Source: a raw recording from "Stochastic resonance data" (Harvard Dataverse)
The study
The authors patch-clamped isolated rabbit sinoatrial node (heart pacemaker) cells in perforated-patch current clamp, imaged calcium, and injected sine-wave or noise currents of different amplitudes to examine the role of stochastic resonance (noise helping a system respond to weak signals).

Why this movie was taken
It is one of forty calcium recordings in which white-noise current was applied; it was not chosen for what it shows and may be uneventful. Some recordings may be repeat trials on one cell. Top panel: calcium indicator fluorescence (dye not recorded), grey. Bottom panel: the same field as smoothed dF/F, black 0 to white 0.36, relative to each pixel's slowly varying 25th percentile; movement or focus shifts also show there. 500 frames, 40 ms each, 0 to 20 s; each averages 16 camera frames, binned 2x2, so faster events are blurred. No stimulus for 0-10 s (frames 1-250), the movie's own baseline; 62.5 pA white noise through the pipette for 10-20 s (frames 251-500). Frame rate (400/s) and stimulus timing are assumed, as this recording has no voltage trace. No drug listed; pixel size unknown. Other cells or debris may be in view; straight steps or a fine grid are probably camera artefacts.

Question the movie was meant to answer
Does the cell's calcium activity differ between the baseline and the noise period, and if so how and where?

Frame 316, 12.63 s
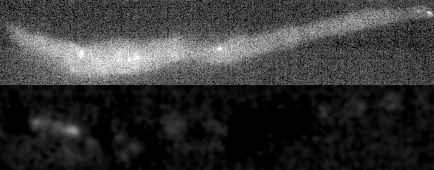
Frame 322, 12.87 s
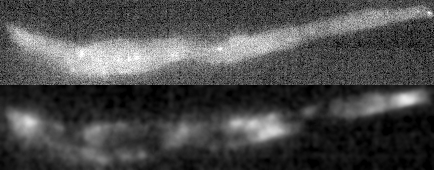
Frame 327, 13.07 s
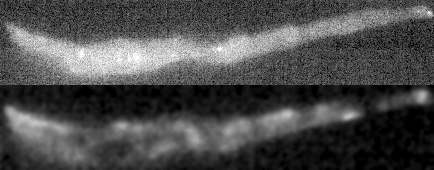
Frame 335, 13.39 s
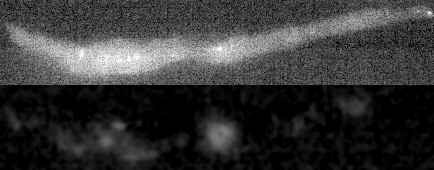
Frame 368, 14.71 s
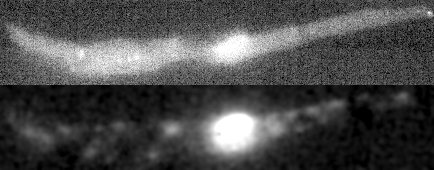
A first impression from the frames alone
Local releases are stronger than the cell-wide rises, reversing the usual order. Frames show the swelling at 14.71, 15.99 and 17.19 s and the body at 14.83, 16.55 and 19.40 s exceeding the dF/F ceiling. The fullest widespread rises (13.11, 18.04 s and neighbouring frames) stay moderate in those same regions. In pacemaker cells an action-potential transient is normally larger than a diastolic local release (established knowledge). Either the widespread rises are partial responses, mostly calcium entry with little store release, or a few regions hold overfilled stores that membrane triggering usually fails to empty (inference). No baseline release is this strong.

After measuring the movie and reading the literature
Two hot patches, not a reversed calcium order
In one quiet heart-pacemaker cell given random current, 3 of 7 strong regional calcium flashes clearly exceeded what the same spot showed in the best whole-cell rise, but most of these flashes happened during or just after widespread activity, so they are better read as uneven responses to the current than as local releases beating a heartbeat-like signal.

Two regions of this rabbit pacemaker cell, the mid-body and the swelling beside its waist, flash strongly during injected noise and not in the preceding ten seconds. The first reader said these local releases exceed the cell-wide rises. That survives only in narrowed form.

Against the claim: most strong flashes are not local. Half or more of the rest of the cell is active within one frame in 6 of 7. If events with at least 80% of the rest of the cell active count as cell-wide, only 1 of 3 other body events and 0 of 5 other swelling events exceed the best cell-wide event, none by 15%. The reader also used the tail (frame 451) of the largest cell-wide rise, whose peak at 448 fell between stills. In the processes, right body and left end that rise is the largest response.

For the claim: against the fullest rises, 3 of 7 flashes (303, 371, 369) are larger at the same pixels by 1.16-1.5 times, three are marginal (1.04-1.12) and one is smaller (0.90). Clipping makes these lower bounds, and absolute fluorescence change is also higher. Camera averaging and smoothing blunt both kinds of event and are unlikely to create the ratio, though raw data were not available.

Movie 609 is the same cell. Its calcium follows the same timetable during noise (correlation 0.57 at lag 0, against 0.16 in baseline), and it is active at the moments of the seven 608 flashes more than at any of 235 shifted timings. The body patch flashes at 303 and 304 in the two recordings and again exceeds cell-wide events in 609, once among 3 non-wide events. The swelling does not repeat: 0 of 2 (80% cut) or 0 of 5 (95% cut), and no timing match (p 0.35). In four movies of other cells no pixel exceeds its cell-wide peak by a quarter.

The best explanation is uneven release evoked by the current in a quiet cell, with weak widespread rises and occasional strong ignition of a patch. Timing is seen; the trigger, store content and whether any rise is an action potential are untested, because 608 and 609 have no voltage. Overfilled stores are not supported: the strongest 609 swelling releases occur within cell-wide events. Regional alternation was tested and not established.

The source paper already reports that noise enlarges and synchronises local releases in dormant cells and that tissue local signals are comparable in size to transients. Small whole-cell transients in dormant guinea-pig cells are known. What is left as new is a same-pixel comparison in one cell that favours a patch in 3 of 7 flashes. It is ordinary behaviour with an uneven spatial pattern.

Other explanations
(a) Definition effect: the strongest flashes are parts of cell-wide events that are uneven in space, so 'local exceeds cell-wide' compares hot cell-wide events with even ones. Strongly supported: at the 80% cut the clear excess disappears in 608. This is compatible with the best explanation and probably accounts for most of the title claim, about 0.6.
(b) Overfilled stores that membrane triggering usually fails to empty. For: large flashes at repeated sites. Against: all 4 strongest 609 swelling releases (0.72, 0.53, 0.87, 0.69) fall inside cell-wide events (0.97-1.00 active). Store content untested. About 0.1.
(c) Regional refractoriness or alternation. Mean lag-1 correlation of regional share -0.02 (p 0.61) in 608 and -0.18 (p 0.12) in 609; the 609 body alone gives p 0.047 and swelling p 0.069, uncorrected. Not established, about 0.1.
(d) Optical weighting at a thin upper edge. It shapes the peak location, but absolute dF is also larger (0.40 vs 0.14 at the same body rows, frames 303 and 448; 448 is one frame before the body's own peak). About 0.05.
(e) Attached or overlying second cell: not excluded, but widespread rises cross the waist together. About 0.05.
(f) Motion or focus as the main cause: about 0.02; a local shift at frame 369 is unresolved.

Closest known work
Nearest opened: PMC13174630. Same: noise enlarges and synchronises local releases in dormant rabbit SAN cells; tissue local signals comparable in size to transients. Left as new: only that in one cell 3 of 7 strong regional flashes exceed the fullest whole-cell rises at the same pixels by more than 15%.
PMC8063038 (opened at keyword passages). Same: dormant SAN cells have local releases, and early small action potentials can give small whole-cell transients. Differs: guinea pig, cAMP/beta-adrenergic stimulation, no hot-patch comparison in what I read.
PMC11592670 (not opened, abstract): larger release units give stronger signals; a possible basis for hot patches.
PMC9855423 (not opened, abstract): wave-like action-potential release and alternation in rabbit atrial cells; a different cell type, and alternation is not established here.

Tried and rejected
Tests the claim needs that cannot be run: voltage for 608/609 (none deposited), caffeine, store-targeted dye, unbinned raw data.
Display clipping as source: rejected, since unclipping raises local peaks.
Motion: no dipole; small spot movement except 1.6 px at x=219, frame 369.
Low-F edge alone: rejected, absolute dF is also larger.
Regional alternation: suggested by eye, not significant overall.
Unrelated spontaneous timing: rejected for the whole cell and body, NOT rejected for the swelling (p 0.35).
Shared timing with other cells: weak (608/610 lag 0 0.12, 609/610 0.28, 608/601 0.26), not relied on.
Automatic mask failed for 599, replaced by an activity mask.
Time averaging: each frame averages 16 camera frames (40 ms) and the dF/F panel is smoothed. Averaging blunts brief signals of either kind; flashes and rises both last 2-6 frames at half height, so it is unlikely to create a 1.3-1.5 ratio, but this was not tested on raw data. The sampled stills did mislead, by showing the tail and not the peak of the 448 event.

